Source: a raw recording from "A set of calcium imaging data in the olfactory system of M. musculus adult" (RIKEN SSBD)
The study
Two-photon GCaMP imaging in living adult mice of olfactory sensory neurons and of mitral/tufted cell dendrites in olfactory bulb glomeruli, under controlled nasal airflow and odor. Series vary airflow rate, odor, dilution, and periodic versus continuous airflow.

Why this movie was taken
It is one trial of many, with mitral/tufted cells (dendrites in glomeruli, inferred), GCaMP variant not recorded. Odor is "Hex" (hexanoic acid or hexanal) 1:100, inferred from a label. Airflow is continuous instead of sniff pulses; the odor itself may be pulsed. Stimulus times are not recorded; onset near 54 s is inferred from sampled trials of the series. Both panels show the same 509 x 24 µm strip (0.66 µm per pixel, enlarged 3x). Top: gray fluorescence, lightly smoothed. Bottom: blurred dF/F against the 47-52 s mean: black no change, red +30%, yellow +80%, white +150% or more (clipped), blue -25%, cyan -50%. There are 207 frames, 0.106 s apart, each averaging 3 scans, covering 47.0-68.8 s of a 76 s recording. No motion or bleaching correction; detector offset not subtracted.

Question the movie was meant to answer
Does fluorescence along the strip change around odor presentation under continuous airflow, and if so where, when and in what direction?

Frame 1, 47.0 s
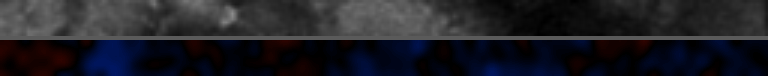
Mitral and tufted cells, the output neurons of the olfactory bulb, probably supply the signal here through dendritic tufts packed into glomeruli. Each glomerulus collects axons from sensory neurons expressing one odorant receptor. Those axons release glutamate onto the tufts, partly via external tufted cells, while periglomerular interneurons restrain both terminals and tufts. Depolarization and spikes admit calcium, which GCaMP reports as brighter fluorescence with a lag; inhibition may lower it if the cells were active at rest.

Sniffing normally delivers odor in pulses and also drives mechanosensitive sensory neurons. Steady airflow removes that rhythm, so the experiment asks how the tufts respond to odor without it, whether by excitation, suppression or adaptation.

The strip crosses several patches of neuropil. The clearest, mid-strip, is about 65 µm wide, a plausible glomerulus, and borders a dim stretch that may be poorly labelled or hold a vessel. A small bright profile among the patches could be a juxtaglomerular cell body or a dendrite. About 7 s before the inferred odor onset, the tufts seem to be at rest: one patch sits modestly below its baseline mean and the neuropil at the near end slightly above. These scattered departures could be spontaneous activity, noise or brain movement, and one frame cannot separate them.

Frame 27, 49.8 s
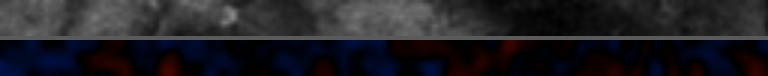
The tufts are not fully silent before the odor. The mid-strip glomerulus and a smaller patch nearer the near end brighten weakly around 47.4 s and again around 49.3 s, by under 10% on average and less than 20% at their brightest. They do not stay in step: at 47.6 s the mid-strip has already dropped about 7% below its mean while the smaller patch is still raised, and the mid-strip makes weaker rises at 48.1 and 48.6 s alone. The near end does not follow at 49.3 s, which argues against a change in illumination.

Brief spontaneous bursts in mitral and tufted cells are a plausible cause: spikes admit calcium into the tuft, and GCaMP then decays over a few hundred milliseconds. The tissue holds still to within a fraction of a micrometre, so movement is an unlikely source. Two coincidences between patches that otherwise vary independently do not show common input, and no regular rhythm is established.

The patch that was low at 47.0 s is the smaller one brightening here, so that dip was probably a trough below a mean that includes such peaks, rather than inhibition. No sustained change has begun.

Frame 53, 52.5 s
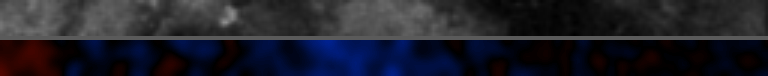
The tufts are still fluctuating around rest, with no sustained response before the inferred odor onset. The mid-strip glomerulus peaks at about 8% above its mean at 50.0 s, dips at 50.5 s, is slightly raised from 50.7 to 51.3 s, dips about 8% at 51.7 s, recovers around 52.1-52.3 s and falls again by 52.5 s. The last dip is no deeper than the one before it and is only beginning, so it is a poor candidate for lasting inhibition.

The near-end neuropil often moves the opposite way, raised at 50.4 and 52.5 s and low at 50.7 s, which also argues against a uniform change in illumination. Separate glomeruli receive different receptor inputs, so their tufts can vary independently, with calcium falling between small bursts. The outline moves by far too little for its border to produce these swings.

In a matching periodic-airflow trial of the same strip, the mid-strip tufts swing by about 25% every 0.60 s before odor. Here the swings are irregular and about a third as large, as expected if steady airflow removes most of the mechanical drive to the sensory axons. These swings set the level any odor response must exceed.

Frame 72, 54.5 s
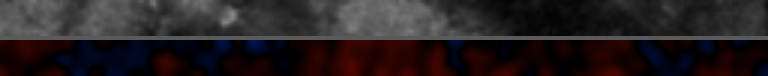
The mid-strip glomerulus's tufts come out of a trough around the inferred odor onset, but there is no clear odor response yet. They return to their mean at 52.7 s, then sink again to about 11% below it at 53.2 s, so there were two dips within a run of low values lasting about a second. The run began before the inferred onset and ends by 53.8 s, and the tissue stays in place, so a lull in spontaneous firing is likelier than odor-evoked inhibition or movement.

The patches then brighten one after another rather than together: the smaller patch by about 14% at 53.7 s, then the near end by 12-14% from 53.9 to 54.1 s, while the mid-strip rises only about 3%. Both rises fade by 54.3 s, and the smaller patch and mid-strip fall 6-7% below their means, as after separate brief bursts. At 54.5 s the glomerulus is about 6% above its mean, still within its resting range. Odor needs time to reach receptors, drive the sensory axons and raise tuft calcium, so this could be a first response or another fluctuation; only persistence would tell.

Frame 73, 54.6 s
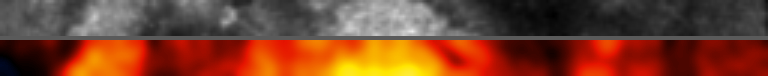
The tufts now show a strong excitation, the first change well beyond their resting swings. Within one frame, about 0.1 s, the mid-strip glomerulus climbs from about 6% to nearly 70% above baseline, with its brightest part at about 80%. The smaller patch, just below its mean before, reaches about 50%, and neuropil beyond the dim stretch about 25%. The near end barely changes, which argues against an illumination jump, and the glomerulus brightens in place with its outline intact, so movement is unlikely to explain it.

The timing fits odor arrival: sensory axons probably release glutamate together and mitral and tufted cells fire a synchronous burst, amplified by external tufted cells and admitting calcium faster than inhibition can restrain it. Unequal gains suggest different receptor input, since concentrated odor can recruit many glomeruli, though out-of-focus fluorescence may account for some of the spread between patches. The slight rise at 54.5 s could have been its leading edge, but the smaller patch gave no warning. Whether it persists under steady airflow is still open.

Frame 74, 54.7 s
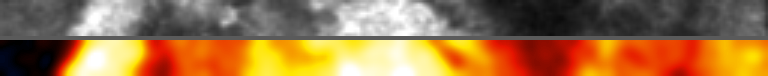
The excitation is still building and has recruited more neuropil. Within another 0.1 s the mid-strip glomerulus and the smaller patch both approach or reach the 150% display limit, while neuropil at the far end rises from roughly 15% to 50-70%. The smaller patch has caught up, so its lag in the last frame, which I read as unequal gain, was more likely a slightly later or slower start.

Sensory input probably continues, with external tufted cells prolonging the tuft depolarization; GCaMP's own rise time could also stretch a shorter burst. The far end now exceeds the dim stretch between it and the glomerulus, so it probably responds locally rather than merely picking up scattered light. The near end stays at or just below baseline beside a sharp boundary with the smaller patch, as expected if its glomerulus receives little input for this odor. So slight a dip does not establish inhibition.

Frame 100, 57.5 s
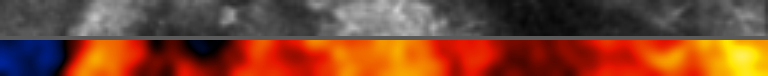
The odor response is a train of bursts, one about every 0.6 s, rather than a plateau. After the first peak at 54.8 s, mid-strip tufts peak again at 55.4, 56.0, 56.6 and 57.2 s, at about 145% falling to 130% above baseline (the first ones partly clipped), and drop to 50-70% between bursts. The smaller patch follows the same beat about 0.2 s later, at 55.6, 56.2, 56.7 and 57.4 s. After its large first burst it reaches only 55-80% and falls to 15-30% in between. Far-end tufts join almost as fast, reaching about 105% by 54.9 s, and peak slightly before the mid-strip. Thin crossing processes there, probably dendrites, stand out from 55.1 s, supporting a local response.

The period matches the artificial sniff of this series' periodic trials, so pulsed odor delivery is the likeliest pacemaker, although residual breathing is not excluded. Each glomerulus probably sets its own delay through receptor input and inhibition; in other work glutamate transients also start at different times in different glomeruli (PMC8059884).

The near end rises up to 10% at 55.3 s, then lies mostly 3-9% below baseline from 56.1 s, possibly suppressed.

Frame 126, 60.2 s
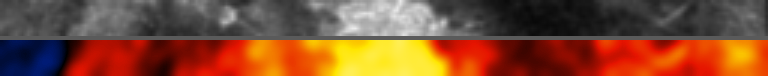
The glomeruli keep bursting on the same 0.6 s beat, but each burst is weaker. Mid-strip tufts peak at 57.8, 58.3, 59.0, 59.5 and 60.1 s, falling from about 124% to 99% above baseline, with troughs steady near 55%. The smaller patch peaks about 0.2 s after each mid-strip burst, falling from about 62% to 50%, and nearly returns to rest in between, at 5-10%. Far-end tufts peak about 0.1 s before the mid-strip; their peaks slip from about 98% to 84% and their troughs from about 60% to 40%. The order is stable: far end, mid-strip, smaller patch.

Such fixed delays suggest one pacemaker, probably pulsed odor, read out differently by each glomerulus. The steady loss of peak height is adaptation, in the sensory axons or in the bulb; in other experiments repeated odor lowered mitral and tufted output while sensory input stayed stable (PMC8474650).

The near end stays 2-11% below baseline. Its dips tend to fall when the neighboring smaller patch peaks, which would suit lateral inhibition from that glomerulus, but the swings are small and the alternation is not distinguishable from chance.

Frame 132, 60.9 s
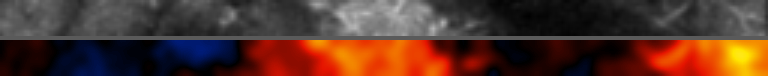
The odor-driven rhythm is failing patch by patch. The smaller patch fires its last burst, from about 5% at 60.1 s to 44% at 60.3 s, then decays to just below baseline by 60.8 s; that fall is roughly what GCaMP clearance would give if spiking stopped. The burst due about 0.6 s later does not come. Mid-strip tufts drop from about 93% to 47% by 60.5 s, manage only a weak burst to about 61% at 60.7-60.8 s, about three-fifths of the one before, and fall again. Far-end tufts still fire almost fully, rising from about 40% at 60.3 s to 75% at 60.7-60.8 s.

The order matches that of each earlier cycle, in which the far end led and the smaller patch came last. A final odor pulse that faded before completing could therefore excite the far end, partly excite the mid-strip and miss the smaller patch.

The near end returns to baseline by 60.7 s, just as its neighbor falls silent. That argues against bleaching or steady drift and fits release from local suppression. Neuropil beyond the smaller patch dips about 5-10% instead, perhaps through periglomerular interneurons, though a slight focus change could contribute.

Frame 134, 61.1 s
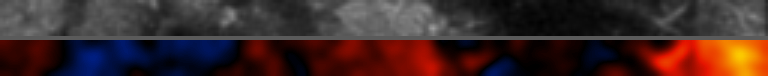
The mid-strip tufts are losing their excitation, while the far-end tufts keep more of theirs. After the weak burst at 60.8 s, the mid-strip glomerulus drops from about 46% above baseline at 60.9 s to about 29% and then 14%, its lowest since the response began and close to its resting range. Earlier bursts were renewed from 50-70%, so this trough is already deeper than any before it. The fall suggests that spiking has largely stopped and GCaMP is clearing calcium. The outline stays in place and the far end only slips from about 62% to 53%, so neither movement nor dimming explains it.

Reduced sensory input, for example the end of odor pulsing, or inhibition outlasting the last burst could cause the fall; only the absence of another burst would show that the response has ended. The smaller patch sits about 8% below baseline and the neuropil beyond it about 4% below, while the near end is about 6% above. That fits a slight local undershoot, perhaps lingering inhibition or reduced resting firing.

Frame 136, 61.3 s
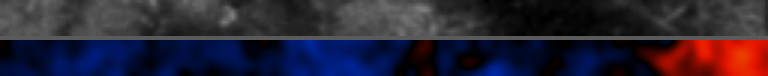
The mid-strip tufts have lost their odor-evoked excitation and are passing below rest. Their calcium signal crosses baseline just after 61.2 s and averages about 6% below it at 61.3 s, near 12% at the near border, while the far border stays marginally raised. The decline slows smoothly, by about 17, 15, 11 and 9 percentage points in successive frames, with no kink at baseline. So this looks like one continuous clearance toward a floor below the pre-odor level, rather than a second, inhibitory event beginning now. A lower floor means the tufts have also lost calcium that resting firing supplied, through inhibition from periglomerular or short-axon cells, an afterhyperpolarization, or less release from the sensory axons.

The next burst, due about now at the earlier beat, does not appear. The near end slips from slightly above to about 5% below its mean, while the smaller patch barely changes at about 9% below, which argues against uniform dimming. These dips are still within the resting swings, so they need to persist.

The far-end tufts decline too, from about 53% to 30%, and are now the only clearly excited region.

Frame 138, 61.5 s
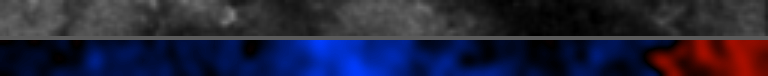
The mid-strip tufts sink further below rest as the last odor-evoked excitation, at the far end, dies away. The glomerulus averages about 16% below baseline, and about 21% in its deepest, near part, now past the resting swings, and the raised patch at its far border has gone. The decline goes on slowing, by about 5 percentage points per frame, as expected for calcium clearing toward a new, lower floor. This supports a genuine post-odor loss of resting calcium, through periglomerular or short-axon inhibition, an afterhyperpolarization or reduced sensory release. The border moves far too little for a sideways shift to produce a dip of this size.

Far-end tufts fall from about 30% to 20% and then 16%, still within the same territory. That decay, roughly halving in 0.2 s, suggests their firing has largely stopped and GCaMP is clearing, so they follow the mid-strip with a delay of a few hundred milliseconds.

The near end drifts back to about 2% below baseline while the smaller patch stays 7-9% low, so the deepening undershoot is local rather than a uniform dimming.

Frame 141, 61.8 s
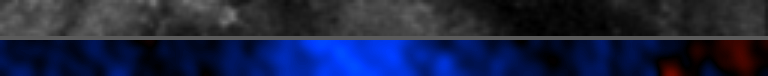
The far-end tufts have now lost nearly all their odor-evoked calcium, so no strong excitation remains anywhere in the strip. Their signal falls steadily from about 16% above baseline at 61.5 s through 13% and 7% to about 4% at 61.8 s, in shrinking patches, as expected if firing has stopped and GCaMP is clearing the remainder.

The mid-strip tufts stay suppressed, and the loss, about 22% below baseline on average and 26% at its deepest, spreads from the near border across most of the glomerulus. A sideways tissue shift should raise one border as it lowers the other; neither rises and the outline holds, so that explanation can be set aside. Lost resting firing, through lingering periglomerular or short-axon inhibition, an afterhyperpolarization or weaker sensory release, remains likelier, though a focus change is not excluded.

The near end reaches baseline at 61.6 s but slips again to about 5% below. A swing of that size is within its resting fluctuation, so it does not show a broader dip beneath the local one.

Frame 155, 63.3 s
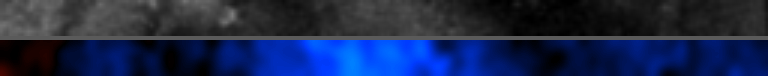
The mid-strip tufts settle into a lasting suppression instead of rebounding. Their signal deepens only from about 22% to 28-29% below baseline, about 32% at its core. The whole fall since the last weak burst follows one smooth decay with a time constant near 0.36 s, so calcium simply cleared to a new, lower floor. On that floor the small resting swings vanish: frame-to-frame variation drops from about 4% before odor to under 1%. Those earlier swings were therefore mostly real activity, and the tufts' resting bursts have now stopped.

Having lasted about 2 s, this is long for a brief afterhyperpolarization. Prolonged periglomerular or short-axon inhibition is possible. Weaker release from sensory axons after strong use is at least as likely: in other work suppressed tuft calcium was nearly always matched by reduced glutamate input (PMC8059884).

Far-end tufts finish clearing their calcium by about 62.0 s, then drift to about 9% below baseline. They had reached over 100% during odor, so undershoot does not simply scale with excitation. The near end still fluctuates, from about 10% below to 2% above its mean, which argues against uniform dimming, though a local focus shift remains possible.

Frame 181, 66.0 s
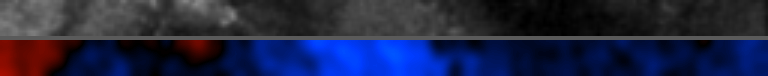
The mid-strip tufts stay suppressed, now for more than 4 s, while neuropil at the near end resumes fluctuating as at rest. The glomerulus is almost perfectly flat at about 28% below baseline until 65.8 s, without resting bursts, and is only 2-3 percentage points shallower by 66.0 s, too little to call recovery. Such a long, flat deficit makes a brief afterhyperpolarization still less likely, and favors prolonged inhibition or weaker resting input from the sensory axons.

The near-end tufts, slightly raised at 63.7 s, sink about 8% below their mean at 64.2 s, then make three separate small rises of about 10%, 8% and 13% at 64.8, 65.4 and 66.0 s. All stay within the pre-odor range, so spontaneous bursting is likelier than a new odor response. Their spacing of about 0.6 s is suggestive, but three peaks do not establish a rhythm. The mid-strip does not follow the first two, consistent with its own resting bursts being locally silenced.

Neuropil beside the bright profile is also locally raised at 66.0 s, while far-end tufts remain about 8-10% low, arguing against uniform brightening. A local focus shift is not excluded.

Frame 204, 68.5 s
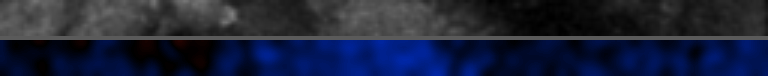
The mid-strip tufts begin to regain resting calcium, in steps rather than smoothly. They dip to about 26% below baseline at 66.5 s, recover to 19% at 66.8-66.9 s, relapse to 24% at 67.2 s, recover to 16% at 67.5-67.6 s, relapse to 23% at 68.0 s, and after a smaller step at 68.2 s reach about 13% below by 68.5 s. The peaks and, more slightly, the troughs move toward rest. Frame-to-frame variation has returned too, after being nearly absent on the flat floor, as expected if small bursts resume while inhibition weakens or sensory input is restored. Rest is not yet reached and the last value may be another peak.

The near-end tufts also keep bursting, up to about 12% at 66.5-66.7 s and about 10% at 67.1 and 67.4 s, with returns to baseline at 66.3 and 67.8 s, and lie just below it by 68.5 s. The smaller patch makes one brief rise of about 6% at 66.7 s. Overall the near end and mid-strip vary independently, as separate glomeruli would. Far-end tufts stay about 7-9% low, arguging against uniform brightening.

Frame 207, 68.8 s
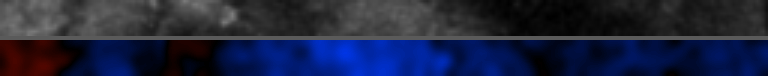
The mid-strip tufts lose part of their recovery: calcium in the glomerulus falls over about 0.3 s from about 13% to 17% below baseline, so the value at 68.5 s was another small peak. The slight fall fits GCaMP clearing after a small burst, with inhibition or weak sensory input still limiting firing. The signal stays above the 26% low at 66.5 s, so recovery is probably under way but incomplete.

Near-end tufts rise from just below baseline to about 7% above it as the mid-strip falls. Such opposition has not been consistent, so it probably reflects independent bursts. The neuropil beside the bright profile peaks about 0.1 s earlier and is already fading, while the smaller patch between them stays about 4-8% low. That patchwork is hard to explain by a simple focus tilt and favors separately fluctuating glomeruli, though noise contributes.

Overall, under continuous airflow, the odor period brought strong, glomerulus-specific excitation in bursts about 0.6 s apart, with fixed delays between patches and gradual adaptation, then a mid-strip suppression still unresolved after about 7 s.

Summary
Mitral and tufted cells probably supply the signal: sensory axons excite their dendritic tufts within glomeruli, local interneurons restrain them, and GCaMP reports the resulting calcium. From 47.0 to 54.5 s the tufts fluctuated irregularly around rest, by less than 15% averaged over each patch. At 54.6 s several patches were excited within about 0.1 s. By 54.9 s the mid-strip glomerulus had reached about 145%, a smaller patch about 125% and far-end tufts about 105%. Excitation then came as bursts about 0.6 s apart, in a fixed order: far end, mid-strip about 0.1 s later, smaller patch about 0.2 s after that. Mid-strip peaks fell from about 145% to 99% by 60.1 s, so the tufts adapted gradually.

The last cycle failed in sequence: the smaller patch fired last at 60.3 s, the mid-strip burst weakly at 60.7-60.8 s, and the far end cleared by about 62 s. Mid-strip calcium decayed smoothly to a flat floor about 28% below rest, without its resting swings. From about 66 s it recovered in steps, to 13% below at 68.5 s and 17% at 68.8 s. Weaker sensory release or lingering inhibition probably explains this deficit.

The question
Yes, fluorescence changes strongly, in both directions and by place. It rises from 54.6 s in the mid-strip glomerulus, smaller patch and far-end tufts (54.6, 54.7 and 60.9 s), in a 0.6 s rhythm. The near end is weakly lowered, mostly by 3-10%, from about 56 to 60.4 s. After excitation ends, the mid-strip falls below baseline from 61.3 s through 68.8 s (61.8 and 68.8 s).

The movie answers where, when and in which direction clearly, but attribution to odor only partly. Odor onset is inferred, its offset is unknown, and there is no odor-free control. A periodic-airflow trial of the same strip shows the same first burst, 0.6 s rhythm, near-end dip and mid-strip suppression, so these are not peculiar to one trial. It differs before odor, when its mid-strip tufts already swing by about 25% every 0.60 s. Sideways movement is too small to explain the changes, but focus is uncontrolled, and without offset subtraction percentages are approximate.

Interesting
1. Mid-strip suppression outlasts excitation by over 7 s, at first with resting bursts nearly abolished, while far-end tufts that reached over 100% drop only about 10%. In the periodic-airflow trial the far end falls about 20%, so the depth is not fixed for each glomerulus. The deficit is fairly certain, its cause is not: in other work suppressed tuft calcium usually accompanies reduced glutamate input (PMC8059884). Test with glutamate or sensory-axon imaging, a structural reference channel and local GABA receptor block.

2. Excitation repeats every 0.6 s under steady airflow, although no such rhythm is established before odor. The period equals the artificial sniff of the periodic trials, so pulsed odor is the likeliest cause; residual breathing or a local oscillation is possible. The rhythm and the delays of 0.1-0.3 s between patches are clear. Test by recording odor concentration and respiration.

3. The near end dips while its neighbors are excited and recovers as the adjacent smaller patch falls silent. This could be lateral inhibition, and the dip recurs in the periodic trial, but it is small and its beat-by-beat alternation with the smaller patch is within chance. Test by repeating trials and optogenetically activating single glomeruli.

